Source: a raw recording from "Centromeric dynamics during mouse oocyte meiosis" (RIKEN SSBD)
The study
A collection of confocal time-lapses of mouse oocytes in meiosis, on SUMO, PIAS ligases, Sgo2 and PP2A at centromeres, and on centromeric cohesion.

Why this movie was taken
It is one of several recordings of oocytes expressing mEGFP-PIAS1, a SUMO ligase; sister recordings use PIAS1(dn), its dominant-negative C350S form. Nobody chose this one for what it shows, so it may be uneventful. Left panel: fluorescence, a maximum projection of 10 planes 2.7 µm apart; green is mEGFP-PIAS1, magenta is H2B-mCherry (chromosomes). Right panel: transmitted light, middle plane only. Field 30 µm, 0.094 µm per pixel; 105 frames about 9.46 min apart, 0 to 983.4 min. No stimulus is mentioned, and the stage at the first frame is not recorded. Limits: 21 frames are missing and black; whole-field jumps are probably the microscope re-centring; projection hides depth; images are smoothed (gamma 0.8), with one fixed contrast per channel for this movie alone, so a weak channel can show mostly background; bleaching is uncorrected.

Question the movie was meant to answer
Not stated in the record; probably, where is PIAS1 relative to the chromosomes over time, and does this change during meiosis?

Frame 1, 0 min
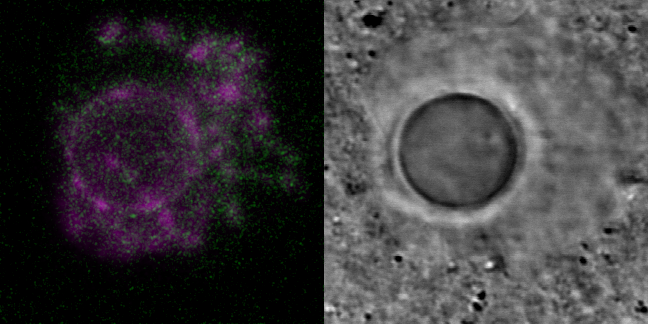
This is a fully grown mouse oocyte still arrested in prophase I, with its nucleus, the germinal vesicle, intact. The clear, organelle-free nucleoplasm, roughly 23 µm across, surrounds one dense nucleolus about 11 µm wide, and granular cytoplasm lies outside it. H2B-mCherry marks chromatin that partly wraps the nucleolus as an uneven rim, with further clumps scattered through the nucleus. That resembles the "surrounded nucleolus" arrangement, which in other work accompanies transcriptional silencing and readiness to mature (PMC9194678), though projection may place chromatin from other depths over the rim.

In such oocytes, high cAMP keeps CDK1 inactive. Once CDK1 activates, the nuclear envelope breaks down, the nucleolus disassembles, and the already recombined homologues condense as bivalents. A spindle then aligns them, and separase cuts arm cohesin in anaphase I, while Sgo2–PP2A protects centromeric cohesin until meiosis II.

PIAS1 attaches SUMO to target proteins, so the recording can show whether it associates with chromosomes as they pass through these steps. For now mEGFP-PIAS1 is dim but clearly nuclear: it fills a region about 22 µm wide, the size of the nucleus, and the cytoplasm is at background. Inside the nucleus it is uneven and grainy, without convincing centromeric foci. Expression from injected mRNA, if that was the method, may still be building up. Whether the oocyte has been released from arrest cannot be told from this frame.

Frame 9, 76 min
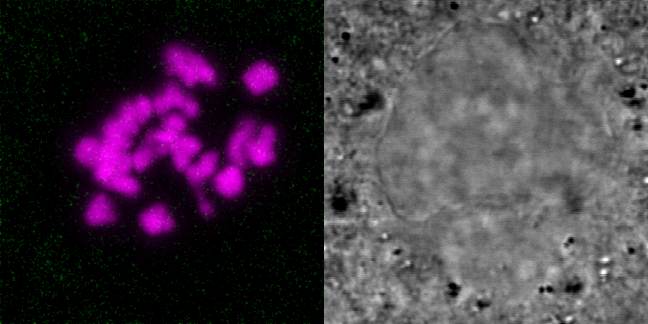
The oocyte has resumed meiosis: its nuclear envelope broke down between 28 and 38 min, and it is now in early prometaphase I. The nucleolus, intact at 28 min, is gone from the plane at 38 min, and its chromatin rim is lost in the projection too, so this is not just a focus change. This speed fits CDK1 activation, which in other work phosphorylates lamins, pores and nucleolar proteins together.

Condensin, also CDK1-driven, probably drives what follows: chromatin goes from thick tangled threads at 38 min to short, compact bodies by 76 min, several separate enough to be single bivalents. Packing explains much of the H2B-mCherry brightening, though continued expression may add. The bivalents remain scattered, without a plate, in a still organelle-poor zone whose faint wavy border may be envelope remnants.

The nuclear mEGFP-PIAS1 drops by almost half between 19 and 28 min, while the nucleolus is still whole, and is gone at 38 min. Its early loss suggests that the nucleus was already becoming leaky, though a shift in depth could contribute; afterwards the protein is probably diluted through the much larger cytoplasm. The remaining specks over chromosomes are not distinguishable from noise, so centromeric binding is not shown.

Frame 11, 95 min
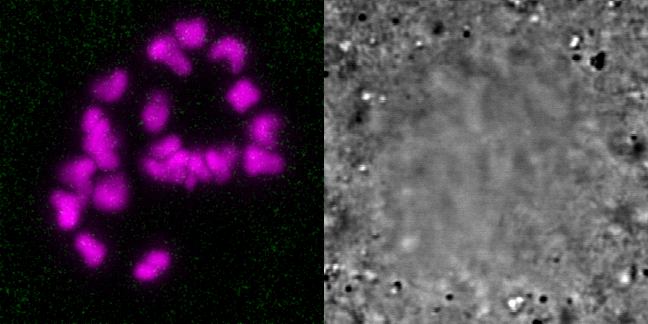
The bivalents have moved apart and outward, turning the crowded group of early prometaphase I into an open, irregular ring. At 76 min they spanned about 18 µm; now they reach roughly 22–24 µm, and most are separate, stubby bodies. About five still lie side by side across the interior, perhaps above or below the ring's centre, since projection hides depth.

In other work on mouse oocytes, microtubules grow into a ball after envelope breakdown, and chromosomes are carried to its surface before forming a belt around the young spindle. The emptied interior fits that, but microtubules are unlabelled here, so this is a guess. Continued condensation probably helps separate neighbours. No metaphase plate exists yet.

The wavy border is no longer visible, so envelope remnants may have dispersed, although a focus shift could also hide them. mEGFP-PIAS1 remains fine, scattered grain on and off the chromosomes, with no paired foci to suggest centromere binding.

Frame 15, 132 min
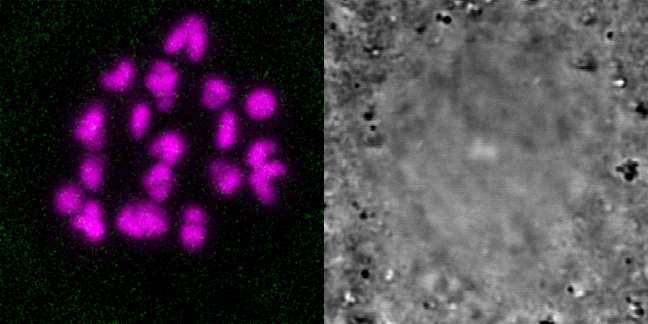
The oocyte is still in prometaphase I, and its bivalents are rearranging rather than aligning. The row that crossed the interior at 95 min has broken into separate bodies and pairs by 113 min, and neighbours keep regrouping until 132 min, when compact bivalents are spread fairly evenly through the projected zone. About 18–20 bodies can be made out, allowing for overlaps, close to the 20 bivalents expected in mouse. Several show two lobes with a groove between, probably homologues still held by chiasmata.

The open ring did not last, so it was weaker evidence for a belt than the last note implied. Chromosomes over a microtubule ball's surface would also project as a filled disc, but spindle microtubules are unlabelled. The group spans about 22 µm, little changed, so the movement is mainly reshuffling, probably through motors and short-lived, lateral microtubule contacts.

mEGFP-PIAS1 is very faint. On average it is slightly higher over the bivalents than in the gaps between them, so a little may coat them, but no focus stands out and no centromeric binding is shown.

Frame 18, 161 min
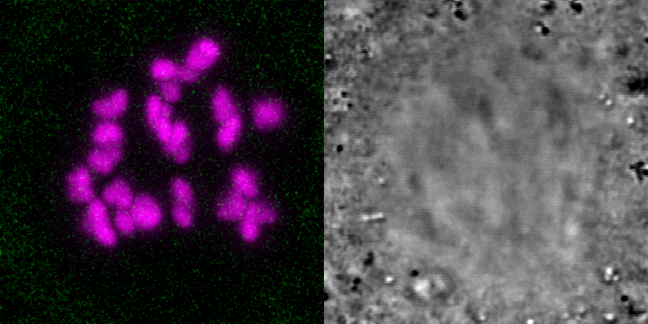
The oocyte remains in prometaphase I, about two hours after envelope breakdown, and its bivalents are now gathering into groups. The set spans about 22–23 µm until 142 min, then draws in to roughly 20 µm, while the evenly spread bodies form chains and clusters with gaps between. The contraction is modest, and tilting of the group could contribute in projection.

Neighbours move differently: two bivalents come side by side by 151 min and lie end to end by 161 min, and a lone central one joins the adjacent pair. Such independent moves suggest motor-driven sliding along microtubules rather than drift of the whole group. One isolated two-lobed bivalent lengthens from about 4 to 4.7 µm, perhaps as its homologues start to be pulled apart against their chiasmata, though rotation into the plane could look the same.

With no common axis or plate, a bipolar spindle cannot be inferred. mEGFP-PIAS1 still shows no centromeric foci above the grain.

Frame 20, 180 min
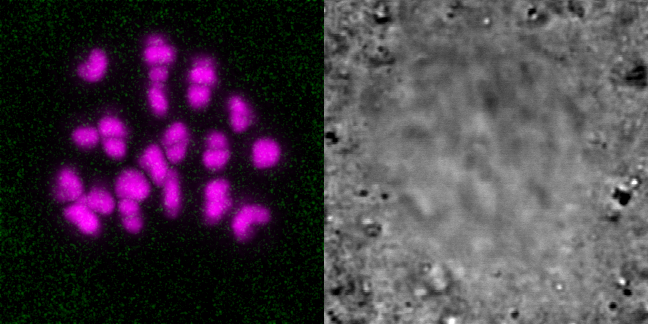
The oocyte is still in prometaphase I, about two and a half hours after envelope breakdown, and its bivalents have regrouped again. The chains and clusters of 161 min have largely opened, so that clustering was transient and not a step towards a plate. The set still spans about 20–21 µm, so individual bivalents moved within a zone of nearly constant size; without an intervening view, most cannot be matched one to one.

What may be new is orientation: roughly half the bivalents, many clearly two-lobed, now lie with their long axes nearly parallel. In other work, bivalents turn this way as the microtubule ball becomes bipolar and sister kinetochore pairs face opposite poles. That is a possible reading, but lateral contact with parallel microtubule bundles could do the same. Most are still about 4–5 µm long, without general stretching, and remain scattered along that shared direction, so stable biorientation is not shown.

mEGFP-PIAS1 still shows no chromosome-associated foci above its grain.

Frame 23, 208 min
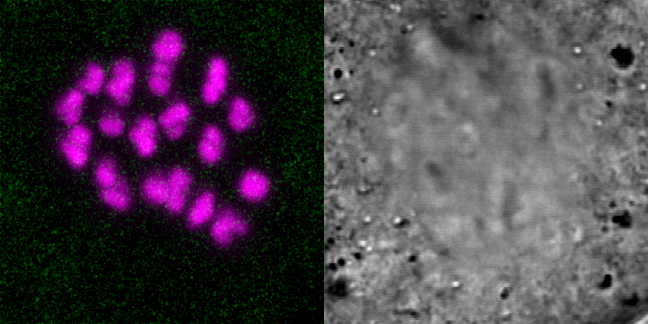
The oocyte is still in prometaphase I, almost three hours after envelope breakdown, and its bivalents keep moving without forming a plate. By 189 min the crowded group on one flank has become a chain; by 208 min it has opened into separate bodies and pairs. Bivalents along that flank shift several micrometres one way while an isolated round one at the opposite edge moves the other way. Several between them stay nearly in place, so this is not simple rotation of the whole group. Motor-driven sliding on a still reorganising spindle probably explains it.

The shared orientation seen at 180 min partly persists, which makes it less likely to have been chance, but it is looser and several bodies are oblique. The set still spans about 20 µm, and elongated bivalents remain about 4–4.7 µm long, without general stretching. A bipolar spindle with stable, tension-bearing attachments is therefore still unproven.

mEGFP-PIAS1 specks occur on and off chromosomes, without convincing centromeric pairs.

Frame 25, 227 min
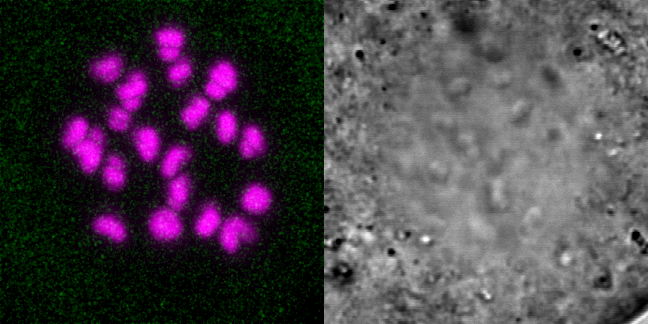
The oocyte is still in prometaphase I, a little over three hours after envelope breakdown, and its bivalents keep exchanging neighbours. On one flank, two touching bodies move from about 2 to 5 µm apart, mostly because one travels outward while the other barely moves. At least one is itself two-lobed, so these are probably separating bivalents rather than homologues parting in anaphase. Nearby, an overlapping cluster resolves into separate bodies, and about 20 can now be counted, matching the full mouse set.

The longest bivalent at the opposite side stays near 4.2–4.5 µm until 217 min, then looks shorter and broader, about 3.5 µm, by 227 min. It may have lost tension or tilted out of plane; either way, its elongation was not a lasting sign of biorientation. The set still spans about 20–21 µm without a plate, and a loose shared orientation remains. Probably, motors and changing microtubule contacts redistribute the bivalents without yet holding them at an equator.

mEGFP-PIAS1 still shows no centromeric foci above its grain.

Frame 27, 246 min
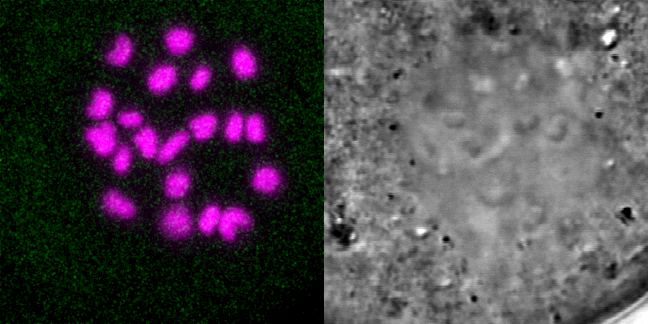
The oocyte is still in prometaphase I, nearly three and a half hours after envelope breakdown, and its bivalents are spreading into looser tiers. Twenty bodies remain countable, with no sign of homologues parting. On one side, two bivalents move from about 4 to 7 µm apart, as one shifts inward and its neighbour stays near the edge. The inner one joins an irregular row across the middle, where two others settle parallel, under 2 µm apart.

This row could be a first gathering at an equator, but eleven or so bivalents remain well above or below it in projection, and similar rows have dissolved before. One central bivalent becomes narrower and slightly longer, about 4 µm, while its neighbour shortens and rounds. This probably reflects turning as kinetochore contacts change, though stretch is possible for the first. The shared orientation is now weaker, further undermining biorientation.

mEGFP-PIAS1 shows no centromeric foci above its grain.

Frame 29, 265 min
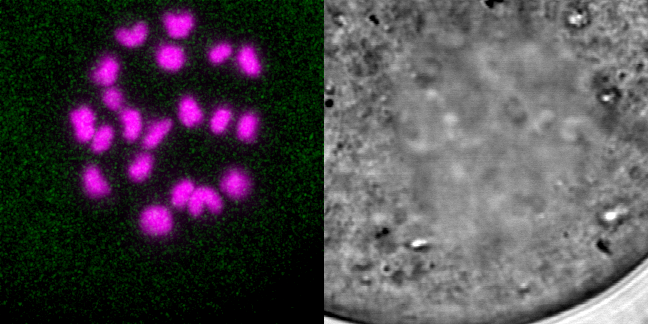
The oocyte is still in prometaphase I, nearly four hours after envelope breakdown, but its bivalents now exchange neighbours less. Each of the 20 can be followed, and the set turns together by roughly 10° about its centre, mostly before 255 min. The spindle, or the whole oocyte, has probably rotated; the later shared displacement is probably stage re-centring. Such cohesion suggests that a common microtubule scaffold holds the bivalents more firmly, though spindle microtubules are unlabelled.

Local movement continues within it. Two bivalents near one edge close from about 4.4 to 2.8 µm apart, whereas two on the opposite side separate from 3.3 to 5 µm. One bivalent in the middle row turns sharply as its neighbours keep their places, consistent with changing kinetochore contacts. The slender central one remains near 4 µm long, so its stretch may be real.

The row persists but gains no members, the set still spans about 20–21 µm, and no plate forms. mEGFP-PIAS1 shows no centromeric foci above its grain.

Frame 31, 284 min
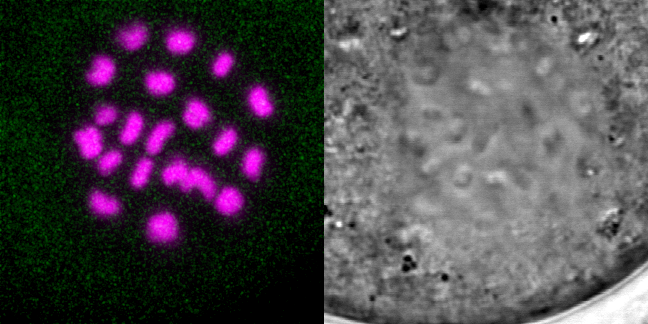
The oocyte is still in prometaphase I, just over four hours after envelope breakdown, and its bivalents are shifting unequally instead of turning as a unit, so the firmer hold I suggested at 265 min was overstated. All 20 remain traceable, with no homologues parting.

At one edge, two bivalents separate from about 2.8 to 4.8 µm, mostly before 274 min. After that, a bivalent and its horseshoe-shaped neighbour near the opposite edge move inward together. The first closes from about 6 to 3.6 µm on the slender central one while leaving the round outermost body behind. Motor-driven sliding toward an equator could do this, but shapes resembling them now appear in the middle plane, so a depth change may contribute.

Several inner bivalents share an orientation again, and the slender one stays near 3.7–4 µm long. This allows, but does not prove, biorientation: the former row has bent, the set still spans about 20 µm, and no plate exists. mEGFP-PIAS1 shows no centromeric foci above its grain.

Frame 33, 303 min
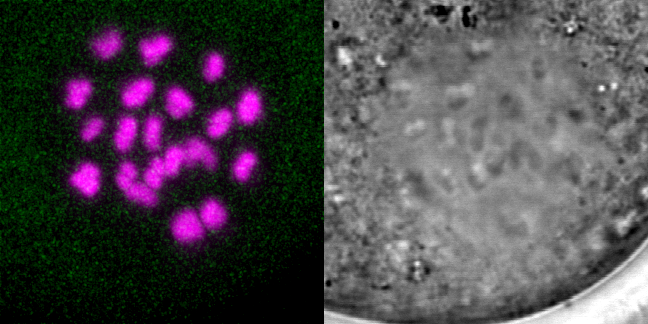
The oocyte is still in prometaphase I, about four and a half hours after envelope breakdown, and five inner bivalents now form a bent, touching chain while others remain scattered. All 20 are traceable, with no homologues parting. The chain's last member moves in abruptly after 293 min, closing from about 4.5 to 2.2 µm on its neighbour. Meanwhile, two round outer bivalents approach steadily, from 6.7 to 2.5 µm apart, leaving the horseshoe-shaped one, which keeps moving inward.

These opposing paths point to motors and changing kinetochore contacts acting on each bivalent separately. In other work on mouse oocytes, many attachments are corrected, probably through Aurora B/C, before biorientation. Beneath this, the set turns by roughly 10°; some cytoplasmic granules seem to turn too, so the whole oocyte may be rotating.

The slender bivalent swings parallel to its neighbour without lengthening, so tension remains unproven. The set still spans about 21 µm, and the chain is not a plate. mEGFP-PIAS1 shows no centromeric foci.

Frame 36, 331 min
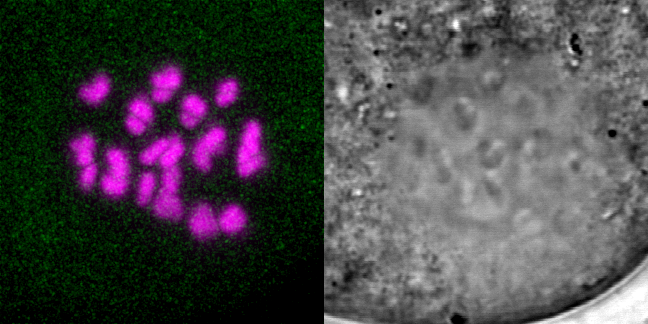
The oocyte is still in prometaphase I, about five hours after envelope breakdown, but its bivalents are drawing together along one axis, perhaps as early congression. The set narrows from about 20 to 17.6 µm by 312 min and 16 µm by 331 min, while its width stays near 18 µm. On both flanks, pairs that were about 5.5 µm apart steadily close to under 3 µm, and others come into contact nearer the centre. Roughly half the bivalents now lie in a loose band across the set.

The five-bivalent chain loosens as its horseshoe-shaped member parts from one neighbour and meets another, so it was not a stable core. Many bivalents point across the band, and several show clearer two-lobed forms, as expected if homologues face opposite poles. Tilting could also narrow the projection, and five bivalents remain on one side and about three on the other, so this is not a plate. No homologues part, and mEGFP-PIAS1 still shows no centromeric foci.

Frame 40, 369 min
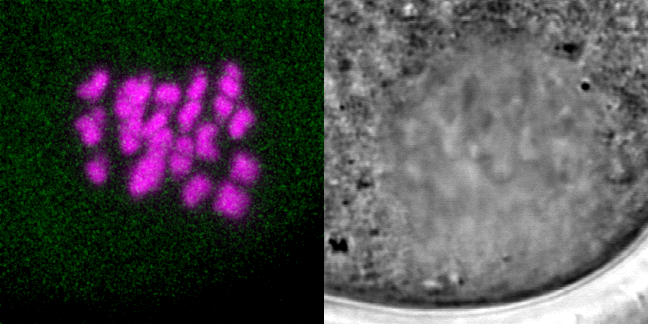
The oocyte is still in prometaphase I, about five and a half hours after envelope breakdown, and its bivalents have become more orderly without congressing. By 340 min most elongated bivalents share one oblique orientation, and many still do at 369 min. A bipolar microtubule array could orient them this way, with homologues facing opposite poles, but lengths of about 3–4 µm do not show general stretching, so tension is unproven.

The set narrows only to about 15 µm along the axis that was shrinking, most of that by 340 min. The loose band then gives way to a crowded central cluster, with bivalents overlapping or end to end along their shared direction and separate ones flanking it. They therefore still occupy several levels along the probable spindle axis, so the early congression suggested at 331 min was not sustained.

No homologues visibly part. mEGFP-PIAS1 looks slightly brighter throughout the oocyte, perhaps from accumulating protein, but shows no paired centromeric foci.

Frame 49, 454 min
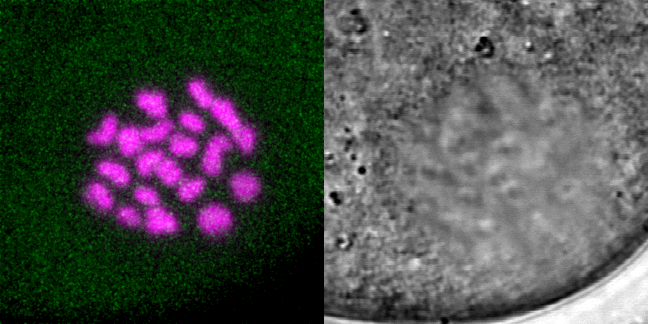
The oocyte is still in prometaphase I, about seven hours after envelope breakdown, and its bivalents remain dispersed even though many share an orientation. The central cluster opens by 378 min, so it was another transient grouping. Some bivalents then line up end to end by 426 min, but these files loosen too, leaving about 20 separate or touching bodies across roughly 16 by 15 µm.

Between 435 and 454 min the set turns about 20° largely together, carrying the shared orientation and a chain of three on one flank with it. A common, unlabelled spindle scaffold probably links them, though whole-oocyte rotation may contribute. A plate seen pole-on could also look like a filled disc, but so many elongated bivalents lying side-on make that unlikely. Most stay 3–4 µm long, so tension remains unproven. Two round outer bivalents never join.

mEGFP-PIAS1 is brighter throughout the oocyte but not outside it, strengthening the case for accumulating protein. From about 444 min it also becomes visible along the bivalents themselves, roughly 1.4 times as bright as the gaps between them at 454 min. This is a diffuse coating of whole bivalents rather than paired centromeric foci.

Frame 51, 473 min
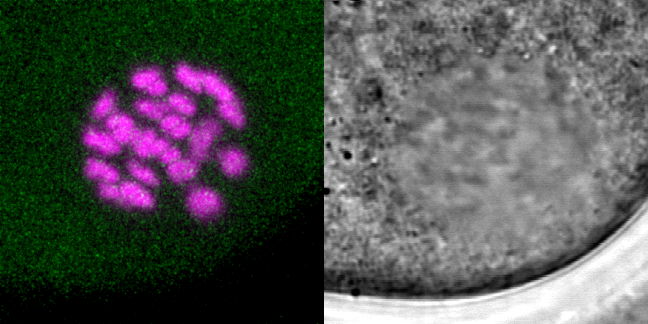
The oocyte is still in prometaphase I, over seven hours after envelope breakdown, and its bivalents are aligning in direction without congressing. About 20 remain countable, none with visibly parted homologues. More of them now lie along one oblique axis: a bivalent on one flank turns into it, and four inner ones form an end-to-end file. One neighbour becomes slimmer and lengthens from about 3 to 4 µm. Microtubule bundles probably guide this turning, but only that body clearly lengthens, and tilt into the plane could explain it, so general tension is still unproven.

The set stays about 15 µm across, with bivalents at several levels along the shared axis, and earlier files of this kind dissolved. The flank chain of three persists, as do the two round outer bivalents. One inner bivalent dims and blurs, probably by moving or tipping in depth. The set's overall displacement is mostly shared with the oocyte's edge.

mEGFP-PIAS1 again traces the bivalents, nearly 1.5 times as bright over them as in the gaps. Its specks are now denser on chromosomes than beside them, but they are scattered along whole bivalents, with no paired centromeric foci.

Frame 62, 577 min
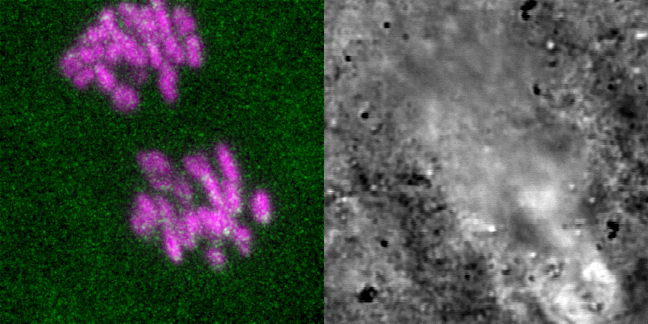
The oocyte has entered anaphase I, about nine hours after envelope breakdown: its homologues have separated into two groups roughly 15 µm apart by 577 min. By 539–558 min, before any visible split, the bivalents form parallel ranks in an oblique band about 18 by 12 µm. This broad array could be a tilted plate or incomplete alignment. It is still undivided at 567 min, though its chromosomes look slimmer, perhaps as homologues begin to part. The near match between their shared direction and the separation axis now supports biorientation, which I had left unproven.

The abrupt split, largely within 10 min, fits separase cutting arm cohesin, which in other work follows APC/C-driven destruction of securin and cyclin B1. Slender chromosomes trail toward the empty midzone, as expected when terminal mouse centromeres lead. No clear laggard is visible, but the upper group is cut off by the field edge, preventing a count.

An elongated organelle-poor zone probably marks the spindle. mEGFP-PIAS1 keeps gathering along the bivalents, about 1.5 times the gaps by 558 min. As the homologues part it sharpens into brighter specks, some pole-facing. Its own signal rises, so this is not just dimmer H2B-mCherry exposing it; centromeric sites are unproven.

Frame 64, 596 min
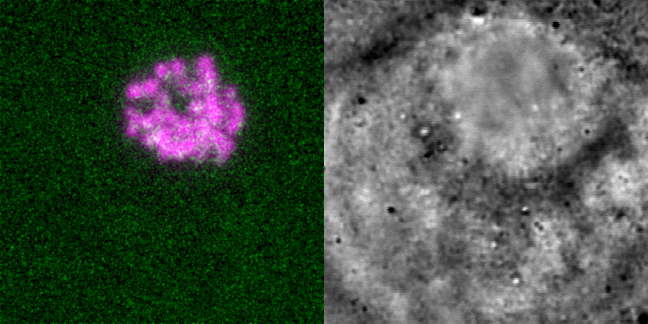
The oocyte is in late anaphase I, probably passing into telophase I, and the chromosome set still in view is packing together. Its slender upper chromosome and lower outlier identify it as the lower group at 577 min. It shrinks steadily from about 13 by 12 µm to 11 by 10 µm, and separate chromosomes at 586 min merge by 596 min into a crowded rosette with a small central gap. Pole-directed pulling probably gathers it, but the chromosomes also look shorter, so a turn toward a pole-on view may contribute.

The sister group has left the imaged volume by 586 min. The field shift seems too small to explain this alone, so spindle elongation or rotation in depth is likely.

The rosette lies in a round, organelle-poor zone, probably spindle remnant. Dark curved borders nearby could be membrane folding around a polar body, but cytokinesis is not shown. mEGFP-PIAS1 builds up on the set to about twice the surrounding cytoplasm. At 586 min it forms separate bright specks; by 596 min it is spread more evenly over the merged chromosomes, without consistent centromeric pairs. Packing of the chromosomes may add to the brightness.

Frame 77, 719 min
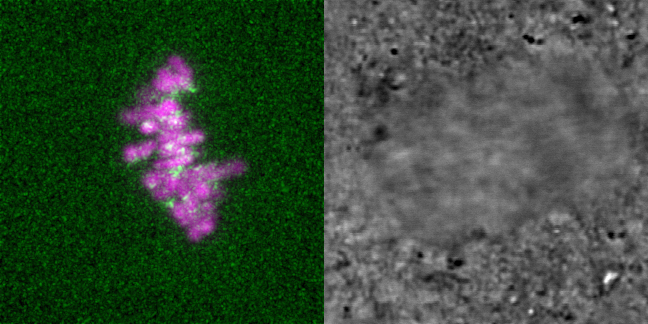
The oocyte completes its move from meiosis I into meiosis II, and mEGFP-PIAS1 now localises clearly. At 615 min the two homologue sets lie about 20 µm apart, with deeply curved membrane near them, probably polar-body cytokinesis. At 615 and 624 min a grainy mEGFP-PIAS1 arc about 6 µm wide edges one set on its midzone side, around a small clear body near the membrane fold. It was absent at 605 min and is not seen beside that set at 671 min, so it is probably transient central-spindle or midbody material, though microtubules are unlabelled.

By 671 min this set has opened into separate chromosomes, without any nucleus visible in the frames available. It carries bright mEGFP-PIAS1 patches mainly at chromosome ends and junctions, as expected for pericentromeres of telocentric mouse chromosomes, though no centromere marker confirms this. The other set, inside the rounded polar body, stays clumped and shows no PIAS1 above its surroundings, so recruitment differs between the two, unless depth hides it.

By 700 min the oocyte's chromosomes form a band about 17 µm long across a large organelle-poor zone, probably a metaphase II spindle. The plate persists at 719 min with a few chromosomes protruding, while the patches shrink to about a third of their area. PIAS1 may leave as sister kinetochores come under tension, but depth or bleaching could contribute.

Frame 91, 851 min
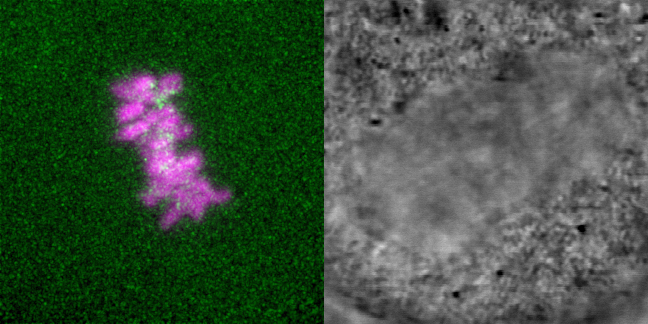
The oocyte is holding a metaphase II plate, and in more than two hours no sister chromatids separate. This fits the arrest known in mouse eggs, where Emi2 restrains APC/C until fertilisation, though it is not tested here. The plate is still being adjusted: at 738 min a chromosome projects far toward one pole, at 756 min a small body lies off the opposite face, at 785 min a group detaches at one end, and at 823 min another small body does. Each is back with the plate within about 20 min. The plate settles from about 17 to 15 µm long. Its tilt wavers, while the organelle-poor zone ends turned by only about 10°, so the spindle probably rotates slightly as chromosomes slide within it. The cell's edge also enters view nearby, perhaps as the spindle nears the cortex, although re-centring could contribute.

mEGFP-PIAS1 patches have mostly faded by 738 min, but a diffuse signal stays on the chromosomes at about 1.6–1.7 times the cytoplasm. A few small patches recur mostly along the plate's interior, where pericentromeres should lie, and a brighter cluster appears between chromosomes at 851 min. This weakens my suggestion that PIAS1 leaves under tension; residual or fluctuating binding, or changing depth, is likelier.

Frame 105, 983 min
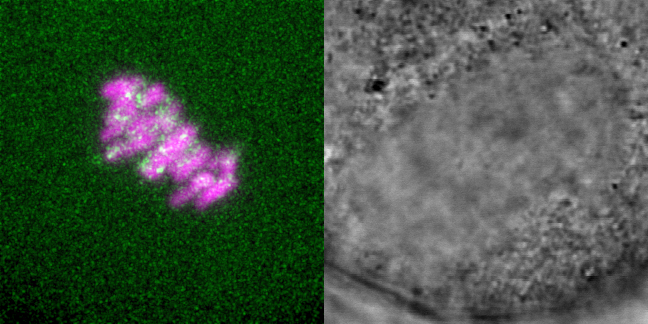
The oocyte remains in metaphase II as the recording ends, nearly five hours after the plate formed, with no sister chromatids parting. This strengthens the case for an arrest, but the plate is still remodelled. By 870 min a gap opens and several chromosomes bow into an arch. At 898 min one end curls toward a pole and a small body lies about 4 µm off the plate. These strays have largely rejoined by 936 min, and the plate is compact by 964 min. Motors and changing microtubule attachments probably pull them back. The plate stays near 15 µm long but tilts by roughly 25°, while the organelle-poor zone turns by only about 10°, so uneven sliding of chromosomes may add to spindle rotation.

mEGFP-PIAS1 patches become more numerous from about 900 min, further weakening the idea that PIAS1 leaves under tension. Many lie between chromosomes, but they no longer favour the plate's interior: by 983 min they are spread as widely as the chromosomes, and some sit on pole-facing tips, where aligned pericentromeres would not be expected. Chromosome association is clear, but exclusive centromeric binding is not.

